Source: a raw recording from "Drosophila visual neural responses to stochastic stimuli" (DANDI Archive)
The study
The authors manipulate ion channel expression in single cell types of the Drosophila motion-detection circuit and ask how the timing of excitatory and inhibitory inputs relates to the speed tuning of the direction-selective T4 (light edges) and T5 (dark edges) cells.

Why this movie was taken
It is one recording of many, across manipulations and genetic controls, and was not chosen for what it shows. This living female fly carries RNAi against the calcium channel cacophony in the amacrine cell CT1, which inhibits T4. T4 and T5 in the optic lobe express GCaMP6f (brighter when calcium rises), imaged by two-photon at 930 nm. Left: fluorescence, fixed contrast. Right: dF/F against each pixel's 25th percentile in this clip, -36.7% (black) to +342% (white). The clip covers 0 to 59.69 s, the first 780 of 12762 raw frames, 4 averaged per frame (about 0.31 s, taking the stated 13 Hz as correct), with 1 px smoothing. Random gratings were among the session's stimuli; what was shown here is not stored. Stored frames appear motion-corrected, so margins and jumps can occur; stripes or uniform flicker are probably stray stimulus light. Scale not recorded; the view may be rotated or mirrored.

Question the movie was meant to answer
Does T4/T5 calcium fluorescence change during the clip, and if so where and when, as distinct from movement, noise or stray light?

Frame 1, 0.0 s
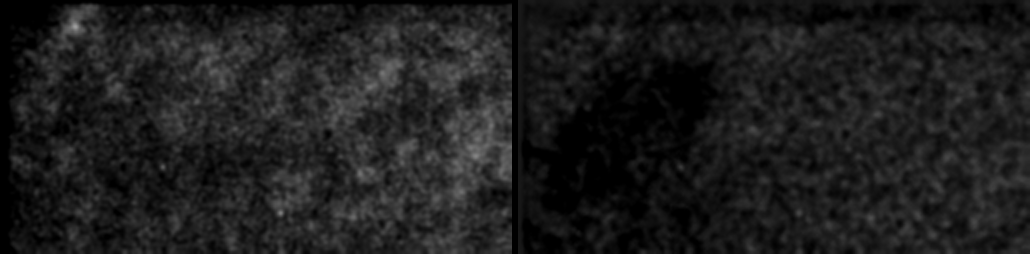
T4 and T5 neurons are the first direction-selective cells in the fly's motion pathway. T4 dendrites in the medulla compare excitation and inhibition arriving from neighbouring points in the eye's view, and T5 dendrites in the lobula do the same for dark edges. Their axons end in the four lobula plate layers, one per preferred direction. When the inputs arrive in the preferred order, the cell depolarises, calcium enters, and GCaMP6f brightens. CT1, a single large amacrine cell with electrically isolated terminals in each column, supplies some of T4's inhibition. Knocking down cacophony, the main presynaptic calcium channel, should weaken CT1's release and so perhaps alter which speeds T4 prefers; this clip alone cannot test that.

At the start most of the labelled neuropil seems to be at rest: GCaMP6f fluorescence is dim and patchy, and dF/F sits near baseline with only fine noise. One elongated patch is the exception, reading about a third or more below its own 25th percentile. Since that baseline comes from the whole clip, the patch must be brighter for most of what follows. Its T4/T5 processes may be about to gain calcium, but tissue shifting into the imaging plane could do the same. I cannot assign layers or separate T4 from T5 here.

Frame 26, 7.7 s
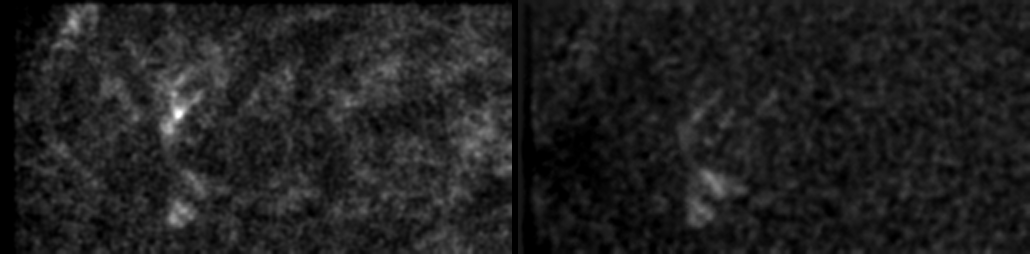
A few T4/T5 processes brighten in two steps while most of the labelled neuropil stays at rest. Within the first 1.2 s a branched cluster inside the earlier dim patch emerges from near background, and it stays bright through 7.7 s. Its dF/F is nonetheless only modest, because that bright state lies close to its own baseline. GCaMP6f decays within about a second in most neurons, so a plateau this long would need continuing calcium entry; a lasting tissue shift could also produce it, although the surrounding landmarks barely change.

The second step looks more like activity. From about 5.2 s a neighbouring two-lobed region brightens gradually, and by 7.7 s its dF/F is clearly above baseline, with a faint strand toward the first cluster. This slow local rise is probably calcium accumulating in connected or adjacent processes, whether driven by a stimulus or spontaneous. Slow local drift in depth is not excluded. Tissue near the adjacent margin remains below baseline, so it must be brighter later.

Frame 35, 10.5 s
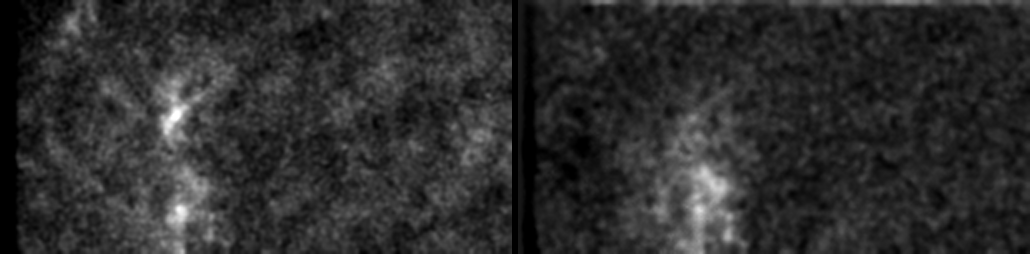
Calcium probably begins a strong rise in a local group of T4/T5 processes. The two-lobed region holds a modest plateau until about 8.6 s, starts upward by 9 s and then climbs without a break: mean dF/F roughly doubles from about 40% at 9.2 s to 80% at 9.8 s and passes 130% at 10.5 s. From 10.2 s elevated dF/F also surrounds it, reaching toward the nearby margin and the lower border. The first cluster joins from about 9.5 s; its dF/F looks smaller only because its baseline is brighter, and in raw fluorescence it gains about as much as the two-lobed region.

A ramp lasting well over a second is slower than the rise of GCaMP6f, so it probably follows synaptic drive that strengthens or recruits cells progressively. The diffuse surround may be neighbouring processes joining in, or out-of-focus glow. A weak gain also appears across the rest of the field and could be a little stray light, but it is far too small to explain the local rise. Tissue has shifted slightly, as a thin bright strip at the opposite margin shows, but that strip appears before the rise steepens, so in-plane movement alone explains it poorly; a local depth change remains possible.

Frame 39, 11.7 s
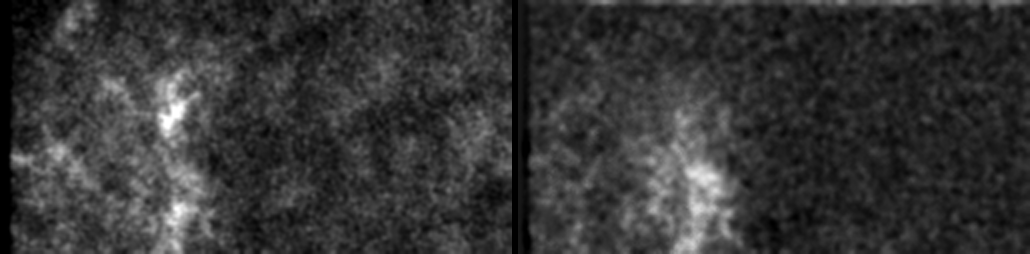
Calcium keeps rising in the active T4/T5 processes and spreads step by step toward the nearby margin. The two-lobed region still climbs, though more slowly, from about 130% to 165% dF/F, and the first cluster gains further. The tissue between them and the margin roughly doubles its dF/F, from about 45% to 80%. A gain that continues for 1.2 s means that calcium entry has not stopped.

The processes at the nearby margin join last. They stay at or below baseline through 11.1 s, a short strand appears at the edge by 11.4 s, and by 11.7 s a branched patch is distinctly brighter, with dF/F above baseline. This fits the earlier inference that this tissue would brighten later. A stimulus reaching neighbouring columns could recruit them in such an order, as could spreading spontaneous activity. However, the black border narrows at the same time, so the brain is shifting, and some processes may simply be entering view or focus. The far neuropil shows only a slight uniform gain, much too weak and even to account for the local rise.

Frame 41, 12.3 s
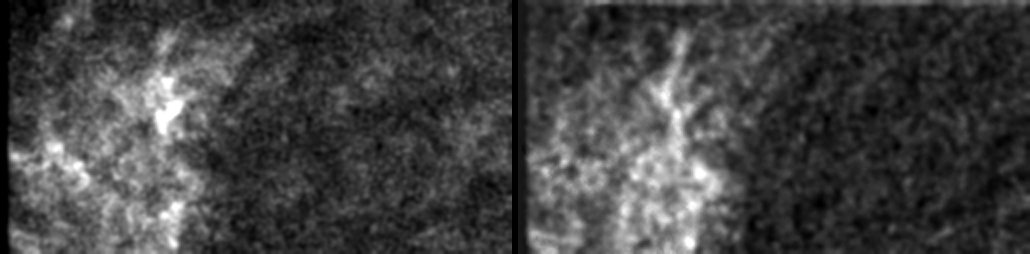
Calcium probably now rises across a broad territory of T4/T5 processes rather than in a few separate groups. The tissue between the two-lobed region and the nearby margin more than doubles its dF/F, from about 80% to 175%, and the margin group recruited earlier goes from about 40% to 120%. The first cluster gains raised dF/F too, and a thin process extending from it away from the two-lobed region appears faintly at 12.0 s and is distinct by 12.3 s. The two-lobed region climbs only a little further, so the new gain lies mainly around it.

Such spread within 0.6 s fits many neighbouring cells receiving shared drive, perhaps from a stimulus, although spontaneous activity would look similar. The far neuropil stays only slightly and evenly above baseline across a fairly sharp boundary, unlike the territory's rise. At 12.3 s, however, the tissue jumps by more than at any earlier time and the familiar landmarks match their usual pattern less well. The thin process and part of the first cluster's gain may therefore be structure moved into view, while the broad diffuse rise had already begun at 12.0 s, before the jump was clear.

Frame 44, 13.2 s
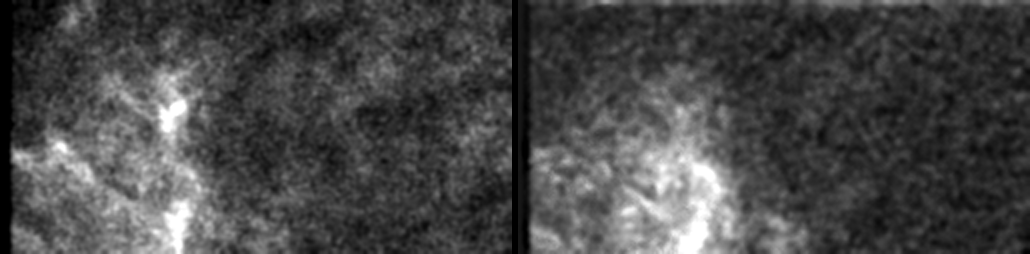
T4/T5 calcium keeps building in the two-lobed region and then crosses the boundary into neuropil that had been quiet. In the two-lobed region mean dF/F climbs from about 190% to 260% at 13.2 s, its highest so far, and from 12.9 s a bright arc lines the boundary. The processes toward the nearby margin have levelled off by then, so the front of rising activity is probably moving back across the tissue. Just across the boundary, a small spot at 12.9 s becomes a clear patch along the lower margin by 13.2 s, with dF/F averaging more than 100%: the first recruitment on that side.

The thin process beyond the first cluster weakens over the interval, and the cluster loses a little dF/F after 12.6 s. The displacement at 12.3 s may have exaggerated both. The broad territory keeps its signal as the tissue settles, which supports calcium over movement. An ordered advance from one set of processes to the next fits a moving stimulus crossing a retinotopic array better than scattered spontaneous firing.

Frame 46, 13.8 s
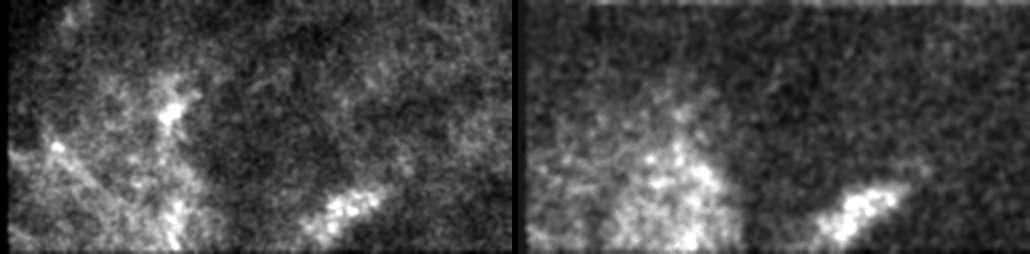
A separate group of T4/T5 processes, inside neuropil that had been quiet until now, undergoes a large calcium rise. A thin oblique strand appears by 13.5 s, and by 13.8 s it is a broad, granular band with parts near the top of the dF/F range. GCaMP6f can rise this fast when strong depolarisation drives calcium entry, and the elongated shape would fit neighbouring cells or terminals sharing input, though I cannot assign it to a layer. The lower-margin patch just across the boundary peaks first, at 13.5 s, and is already falling as the band strengthens. Activity has therefore moved on from one set of processes to the next, as a stimulus moving across the visual field would produce; a spontaneous wave is less likely but not excluded.

The two-lobed territory stays elevated, but it has begun to fall from its 13.2 s peak and its continuous arc breaks into patches, so the calcium build-up there has stopped. A local, oblique band does not resemble stray light. The tissue still shifts slightly, but displacement cannot easily light neighbouring sites in sequence.

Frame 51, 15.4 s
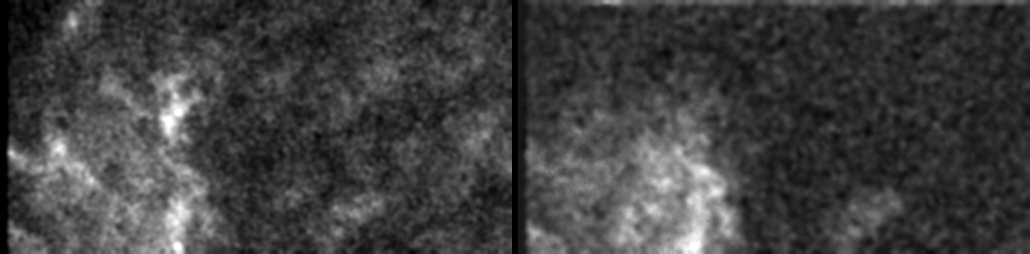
The oblique band of T4/T5 processes completes a brief calcium transient, and the activity moves on past it. The band peaks at about 14.2 s, when a row of bright spots, possibly individual terminals or varicosities, extends it at one end; weaker gains reach the far edge of the neuropil at 14.2 to 14.5 s and then fade. From the lower-margin patch at 13.5 s to the far edge, the peak has therefore crossed this neuropil in about a second, in spatial order, which is what neighbouring columns would do as a moving edge passes their receptive fields. The band's fluorescence falls by half within about 0.6 s of its peak and is weak by 15.1 s, as GCaMP6f allows once calcium entry stops. Nearby landmarks persist as it fades, so a real transient is likelier than tissue passing through focus. A faint remnant at 15.4 s is too weak to call a second response.

The two-lobed territory behaves differently: it declines only from about 230% to 200% dF/F, and its boundary arc is again clear by 15.4 s. Calcium entry there probably continues after the front has left, though slow focus drift remains possible.

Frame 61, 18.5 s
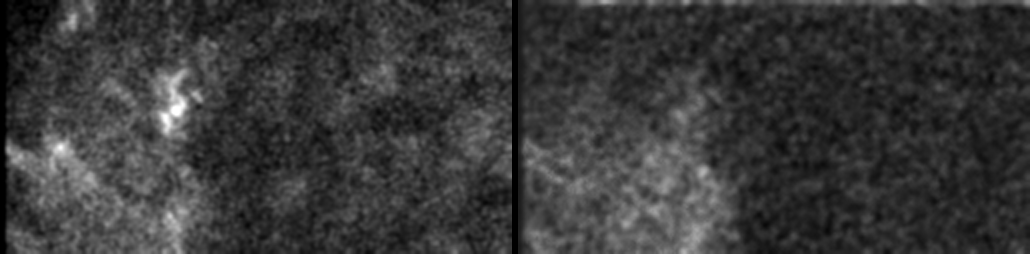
T4/T5 calcium in the two-lobed territory declines steadily as the drive behind it weakens. The bright boundary arc is still strong at 16.0 s, breaks into patches from 16.3 s, and by 18.5 s mean dF/F has fallen from about 200% to 115%: still clearly raised, but under half its 13.2 s peak. The territory takes roughly five seconds to lose half its signal, far slower than the oblique band and slower than GCaMP6f's usual decay, so calcium entry is probably tapering off, or many cells are stopping at different times. The first cluster stays bright and looks crisper at 18.5 s, which argues against a general loss of focus or bleaching, although a slow local depth change could still contribute.

The oblique band's remnant is clear at 15.7 to 16.0 s, about 45% dF/F, and gone by 16.9 s. Fine streaks across the 16.0 s frame suggest movement, so its apparent strength there is unreliable. The rest of the far neuropil now sits about 20 to 25% above its own baseline. Dim and bright tissue gain the same absolute amount and no group of cells is favoured, so this is probably light from a brighter stimulus screen and not calcium; it accounts for only a small part of the territory's signal.

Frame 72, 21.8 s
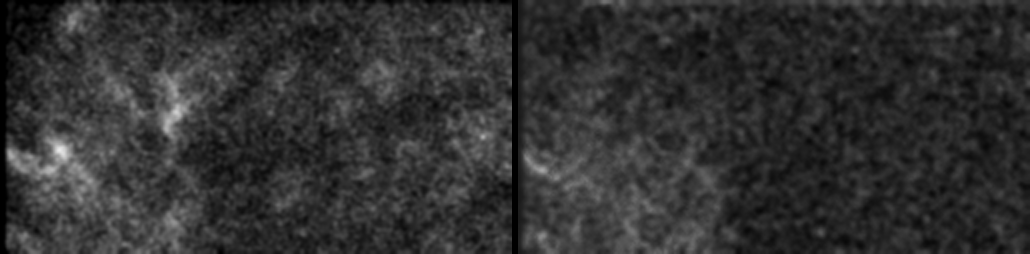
T4/T5 calcium in the two-lobed territory keeps sinking toward rest. Its mean dF/F falls from about 115% at 18.5 s to 80% at 20.0 s, when it still fills a rounded area, and to about 60% at 21.8 s, part of which is the even background gain, with no new surge. Counting from its peak at 13.2 s, the decline has lasted more than eight seconds, much longer than GCaMP6f needs once calcium entry stops. Synaptic drive is therefore probably tapering, or many cells are falling silent at different times.

The processes at the nearby margin lag: a curved strand there remains bright, with dF/F near 80% and almost no loss over the interval, so calcium entry may continue locally.

The first cluster dims and blurs at 20.3 to 20.6 s, sharpens at 21.2 s and is a thinner branched shape by 21.8 s. That looks more like focus change than calcium, so its crispness at 18.5 s was weaker evidence against depth drift than I suggested. The far neuropil keeps its uniform, probably optical, offset without any local response.

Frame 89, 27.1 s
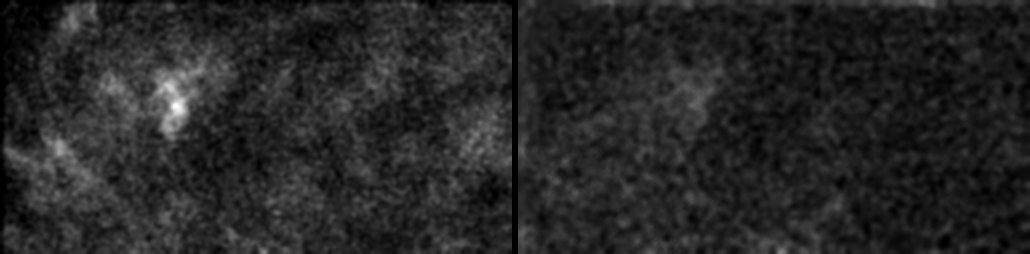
T4/T5 calcium in the two-lobed territory nearly completes its return toward rest, while a weak new response probably crosses the field. The territory's dF/F falls to about 20% by 27.1 s, with a small pause or bump at 24.6 to 25.5 s. From 25.2 s a faint oblique strand appears in the lower part of the far neuropil, a small spot shows deeper in it at 26.2 s, and a patch near the lower margin stays raised to 27.1 s. Each is weak, but activity crosses the neuropil at 24 to 26 s in other flies of this dataset too, including a genetic control, so a weak answer to a stimulus is likelier than noise. The even background offset falls away between 22 and 27 s, as if the stimulus screen were darkening; a dark edge passing, which T5 prefers, would do this, but that is a guess.

The first cluster is dim and blurred at 24.6 s, narrow at 25.2 s, then much brighter and fuller from 26.2 s, with modestly raised dF/F that persists at 27.1 s. Its rise coincides with this weak response, so renewed calcium entry is possible, but the preceding blur and changed outline make a focus shift about as likely. The margin strand weakens, shows again at 24.6 s and has lost most of its dF/F by 27.1 s.

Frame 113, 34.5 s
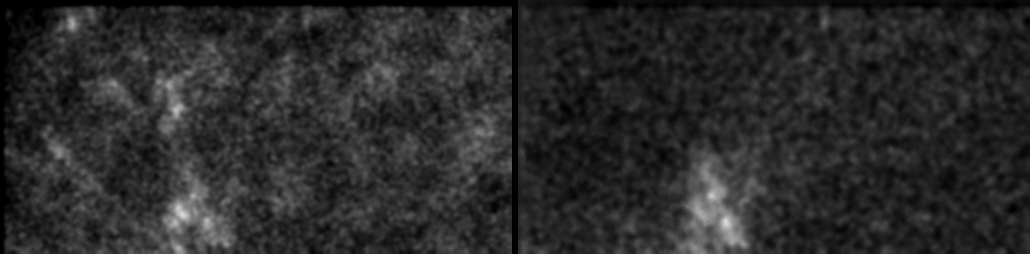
A wave of T4/T5 activity crosses the field after several seconds of quiet. It starts at 32.9 s at the far edge of the neuropil, and by 33.2 s it fills a strong oblique band: two granular rows flanking a dimmer gap, with fainter strands behind. At 33.5 s separate bright spots and rings flare within it, possibly terminals; at 33.8 and 34.1 s a single bright row lies progressively nearer the boundary, and at 34.5 s the signal crosses into the two-lobed region below the first cluster while the far neuropil is nearly quiet. Each site is bright for under a second, as GCaMP6f allows when calcium entry is brief, so the row is not one structure moving but successive cells firing in spatial order. A moving edge swept across a retinotopic array would do this, and other flies of the dataset, including a genetic control, show sweeps in this order at the same moment, so spontaneous activity is unlikely.

This order is the reverse of the 13 to 14.5 s passage, when the far edge was reached last. Landmarks persist, so tissue movement cannot explain it.

The first cluster keeps its modest rise to about 29.5 s, then fades gradually, too slowly for a single brief transient; focus drift remains possible.

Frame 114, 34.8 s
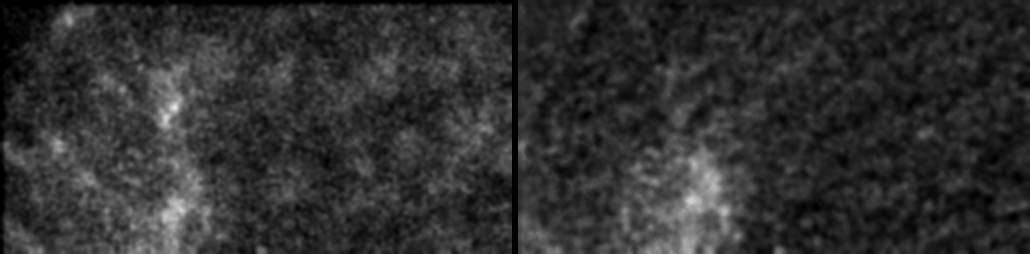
T4/T5 calcium keeps rising in the two-lobed group below the first cluster, and the wave moves on toward the nearby margin. Mean dF/F in the two-lobed region climbs from about 100% to 140% within 0.3 s, although its bright spots rearrange, and the tissue on its margin side goes from about 20% to 70%. Having just crossed from the far neuropil, the activity now recruits the next cells in line, as a moving edge would across neighbouring columns.

Movement makes the fine detail less certain than the overall rise. The tissue jumps at this frame, the black border narrows, a strip of tissue appears at the nearby margin, and fine streaks cross the far neuropil, so some dF/F gain may be structure displaced from its baseline position or brought into focus. The far neuropil otherwise stays near baseline, which argues against stray light as the source of the local rise.

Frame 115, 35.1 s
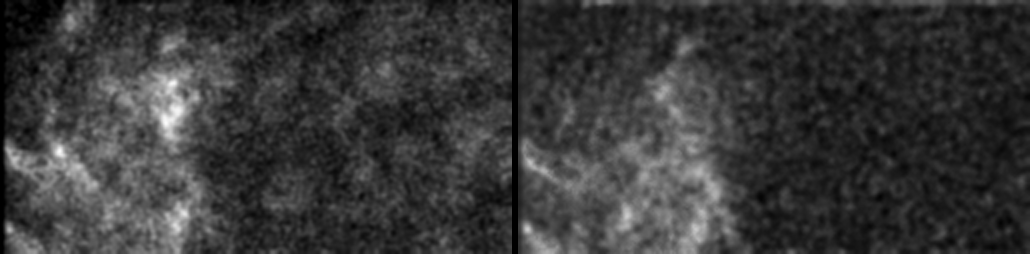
T4/T5 calcium rises across the whole territory between the first cluster and the nearby margin, as the wave passes beyond the patch that led it. In 0.3 s the granular rise on the margin side grows from about 70% to 115% dF/F, a branched strand at the margin triples its dF/F, and the first cluster becomes brighter and fuller with a thin process extending beyond it. The leading patch stops rising and weakens at its centre, so its own calcium entry may already be easing. Shared synaptic drive reaching neighbouring cells at slightly different times would fit.

The pattern closely resembles 12.3 s, including the thin process and the sharp boundary with the other neuropil, so the same processes are probably driven again, this time after the far neuropil instead of before it. Both episodes coincide with a tissue shift, and the crisp strands may owe something to it. But the rise continues after the jump at 34.8 s has largely reversed, and it takes its place in an order that began at the far edge, which a tilt or depth change would not produce.

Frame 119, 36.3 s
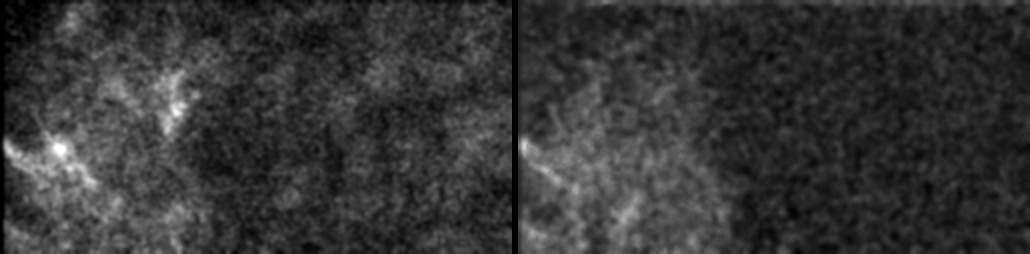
T4/T5 calcium in the territory between the first cluster and the nearby margin peaks and begins to fall, in the order in which its cells were recruited. The two-lobed region and first cluster are already falling at 35.4 s, the tissue between them and the margin peaks then at about 125% dF/F, and the margin strand peaks last, at 35.7 to 36.0 s. This is the wave's end at the nearby margin, about three seconds after it started at the far edge. By 36.3 s the spots and the boundary arc have softened into a diffuse rise that is still substantial, near 100% dF/F in the middle of the territory and about 80% in the two-lobed region. The thin process beyond the first cluster fades by 36.0 s.

The two-lobed region loses nearly half its signal within about 1.5 s of its peak, faster than after the earlier episode, so calcium entry there has probably eased sharply. The strip along another margin is back at 36.3 s, much as at 35.1 s, yet the territory is weaker, so in-plane displacement alone explains the fall poorly. The far neuropil shows only a weak, even gain, probably stray light returning.

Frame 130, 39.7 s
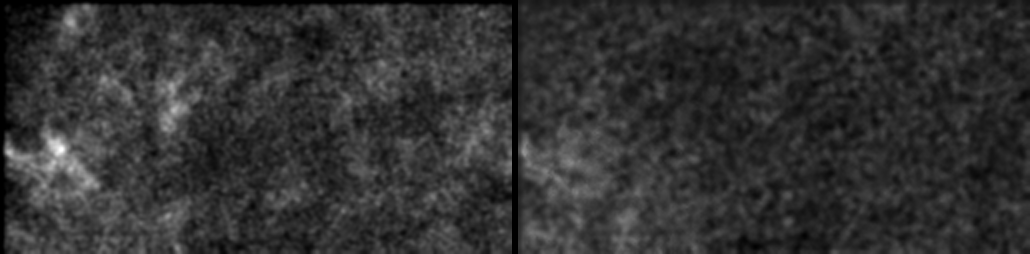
T4/T5 calcium in the territory between the first cluster and the nearby margin sinks slowly, with no new response. The boundary side goes first: allowing for the even background gain, the two-lobed region is near rest by 39.1 to 39.7 s, and by then the raised signal is confined toward the nearby and lower margins. The margin strand lags. It still holds most of its signal at 38 s and more than half at 39.7 s, with dF/F near 85%, so calcium entry there probably continues longest, as after the first episode.

This tail lasts more than three seconds after the fast first part of the decline. Such a slow end suggests tapering drive, or cells falling silent at different times, rather than one GCaMP6f decay. The first cluster and the margin's bright branches stay recognisable despite small shifts, which argues against simple displacement, though slow depth drift remains possible. The far neuropil has no local response, but it again sits evenly about 20% above baseline, as it did from about 15 to 21 s, which fits light from a brighter stimulus screen.

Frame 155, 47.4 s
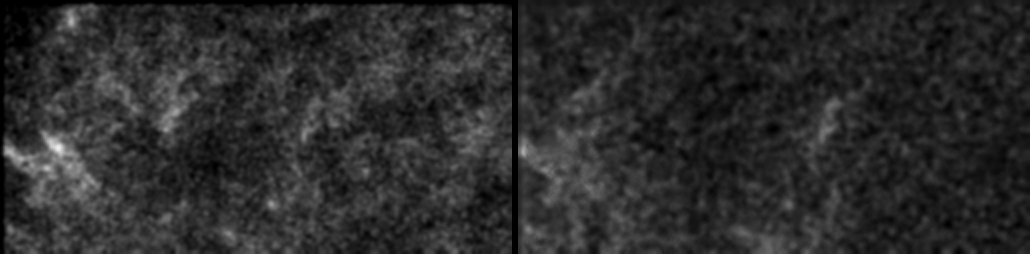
A second far-to-near wave of T4/T5 activity, weaker than that of 33 s, crosses the field after several quiet seconds. At 45.2 s the far neuropil has no local signal. A faint patch appears well inside it at 45.5 s; at 45.8 s a pair of granular patches lies nearer the boundary; at 46.2 to 46.5 s an intense compact spot and branches reach toward the lower margin; and at 46.5 to 46.8 s the lower margin itself is brightest. By 47.1 to 47.4 s the nearby-margin territory gains in turn, its margin strand from about 50% to 75% dF/F, while only a weaker strand is left of the far signal. This ordered recruitment takes about two seconds and matches the direction of the 33 s wave. Other flies of the dataset, including a genetic control, respond at the same moment, so a repeated moving stimulus is much likelier than spontaneous firing. Meanwhile the even background offset starts to fall, as it did near 24 s, so a dark edge, T5's preferred stimulus, is a reasonable guess.

Before the wave, the margin strand had sunk only to about 50% dF/F, while the two-lobed region was at rest. The first cluster falls below baseline from about 41 s and partly recovers by 47.4 s, through lower resting calcium or focus drift.

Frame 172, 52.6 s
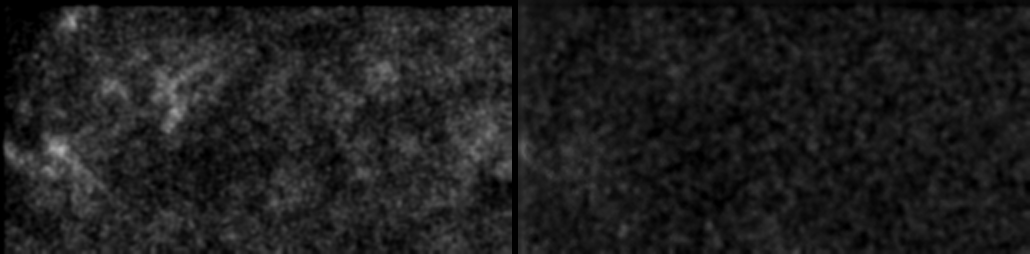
T4/T5 calcium settles back toward rest across nearly the whole labelled neuropil, with no new large response. The far-neuropil strand is gone by 48.3 s, so that group's transient ends within about two seconds of the 46.2 s peak, as GCaMP6f allows once calcium entry stops.

The nearby-margin territory, which gained at 47.1 to 47.4 s, sinks more slowly: its strand still stands out at 48.3 s, a patchy rise remains at 49.8 s, and by 52.6 s only a trace is left at the edge. As after the earlier episodes, such a tail suggests drive tapering off or cells falling silent at different times. The even background offset also disappears between 47 and 51 s, and part of the apparent fall in dF/F everywhere is this loss of stray light. The margin branches remain visible in raw fluorescence while dF/F fades, which argues against their simply leaving view, though slow depth drift could contribute.

The small lower-margin patch lasts weakly to 51.7 s, too long for one brief transient, so it may reflect continuing calcium entry or displaced structure. The first cluster brightens by 48.3 s and dims again by 52.6 s, ending near where it began; a weak, slow response just after the wave and a passing focus change are both possible.

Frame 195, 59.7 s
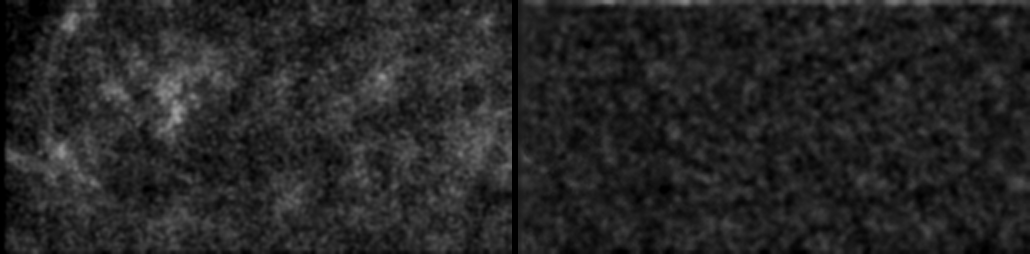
T4/T5 neurons stay at rest for nearly all of this interval. The last trace of raised dF/F beside the nearby margin is almost gone by 53.8 s, so the territory's slow tail is over, and no band or wave appears in the far neuropil.

From about 58.5 s to the end, fluorescence rises slightly almost everywhere, by the same small amount in dim and bright tissue, as stray stimulus light would. A bright strip along another margin and a thin curved process between the margin landmarks show a tissue shift as well. On top of this the two-lobed region and the first cluster gain a little more than their surroundings at 59.4 to 59.7 s. This could be the start of another response, but the cluster also turns crisp after blurring around 57.2 s, so focus change is at least as likely.

Over the whole clip, the ordered waves at 12 to 14.5, 33 to 36 and 45.5 to 47.4 s are the strongest evidence for T4/T5 calcium responses, and other flies of the dataset, including a genetic control, respond at the same times. A shared stimulus schedule therefore probably drives them. Which stimulus it was, and any effect of the CT1 knockdown, cannot be read from this clip.

